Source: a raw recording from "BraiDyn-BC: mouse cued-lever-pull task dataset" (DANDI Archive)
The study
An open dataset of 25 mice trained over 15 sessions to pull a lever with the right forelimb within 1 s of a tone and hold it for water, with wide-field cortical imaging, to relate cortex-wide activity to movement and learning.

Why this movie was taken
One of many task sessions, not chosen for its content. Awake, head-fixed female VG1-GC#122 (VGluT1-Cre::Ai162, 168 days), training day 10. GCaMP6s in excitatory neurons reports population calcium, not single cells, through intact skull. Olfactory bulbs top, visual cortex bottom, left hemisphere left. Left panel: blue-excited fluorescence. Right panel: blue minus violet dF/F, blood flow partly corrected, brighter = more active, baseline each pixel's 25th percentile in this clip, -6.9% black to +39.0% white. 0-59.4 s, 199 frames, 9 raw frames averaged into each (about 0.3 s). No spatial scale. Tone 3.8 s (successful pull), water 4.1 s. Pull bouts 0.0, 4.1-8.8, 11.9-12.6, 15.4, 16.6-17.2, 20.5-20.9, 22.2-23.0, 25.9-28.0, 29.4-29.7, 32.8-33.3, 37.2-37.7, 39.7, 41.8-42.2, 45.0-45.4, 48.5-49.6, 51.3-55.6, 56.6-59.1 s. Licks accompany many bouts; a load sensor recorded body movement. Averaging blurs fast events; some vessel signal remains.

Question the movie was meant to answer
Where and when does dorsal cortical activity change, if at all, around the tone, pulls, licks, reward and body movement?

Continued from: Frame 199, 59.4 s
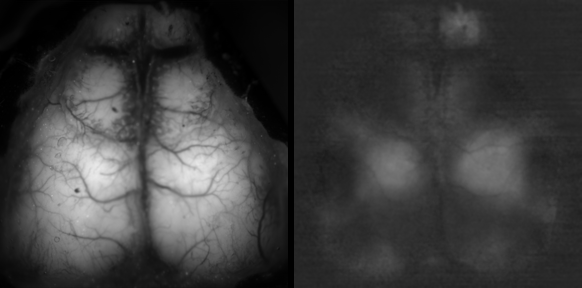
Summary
Excitatory neurons across the dorsal cortex work as connected networks, and GCaMP6s reports their pooled calcium with a slow decay. In this mouse they kept switching between a few shared states. Limb sensorimotor cortex was active in both hemispheres around most pulls (0.0, 17.1, 34.2, 42.9 s; hardly at 39.7 s) and stayed active through long ones (4.5-8.4, 51.3-55.6, 56.6-59.4 s). Its activity rose and fell with the load sensor, so paw feedback and posture probably drive it. Frontal motor and lateral, probably whisker or face, cortex joined close to some pulls (15.3, 29.1, 44.4-45.0, 56.4 s), but also lit up more weakly with no pull (18.6, 47.1 s). During several pauses, retrosplenial or visual cortex rose while sensorimotor cortex fell below baseline (2.4, 32.7, 36.3, 41.4, 48.0 s). Cortex-wide rises at 3.3, 33.0 and 48.3 s followed three of these quiet states. The rewarded trial gave a strong, left-biased response at 4.5 s; the unrewarded 48.5 s pull also gave a strong one, peaking near 49.5 s. By 59.4 s only the limb territories remained clearly active in cortex, and they were fading.

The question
The movie answers this partly. Activity changes around most pulls, mainly in limb cortex of both hemispheres (0.0, 34.2, 58.8-59.4 s), with frontal-lateral cortex joining only sometimes (15.3, 29.1, 45.0, 56.4 s). The crossed left bias expected for the right forelimb is clearest at 3.6-8.7 s and shows briefly at 48.6 s and near 55 s, but the right often leads in short pulls. Tone, pull and water fall within about 0.3 s in a single trial, and the 3.3 s surge came first, with licks starting at 3.5 s, so their effects cannot be separated. Body movement tracks limb cortex (correlation about 0.8 in 2 s bins) but not clearly frontal or retrosplenial cortex; long pulls and movement coincide, so their shares cannot be told apart. Licks often overlap pulls, but frontal-lateral activity at 15.3 and 18.6 s had none nearby. Averaging blurs preparation with execution, and some vessel or optical signal remains.

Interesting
1. The frontal-lateral pattern at 15.3 s recurs almost identically at 29.1 s, weaker at 44.4-45.0 s and partly at 56.4 s, close to logged pulls. It also appears in part at 18.6 and 47.1 s without a pull, and in two other sessions of this mouse close matches arise between pulls. It is therefore unlikely to be a pull command; whisking, other face movement or an arousal shift is a better guess. I am confident of the recurrence, but unsure of the cause. Aligning unaveraged frames to whisker and face video would test it.

2. Posterior cortex activates after some pulls in one hemisphere, as a ring on the right at 30.3 s and on the left at 46.2 s. Higher visual areas around primary visual cortex could produce this, through visual input or rebound from suppression. Confidence is low to moderate. Retinotopic mapping, eye tracking and sessions in darkness would help.

3. Retrosplenial activity with suppressed lateral cortex at 2.4, 32.1-32.7 and 48.0 s precedes cortex-wide rises, with body movement below the session average each time. It may mark quiet wakefulness ended by arousal or movement; in another self-paced lever task, mice also tended to move less before pulling (PMC9671502). It is not required, since the fast rises at 15.3 and 29.1 s came without it. With three cases, confidence is low to moderate. Pupil recordings and finer load traces could test this, with full hemodynamic correction checking whether the suppression is neural.

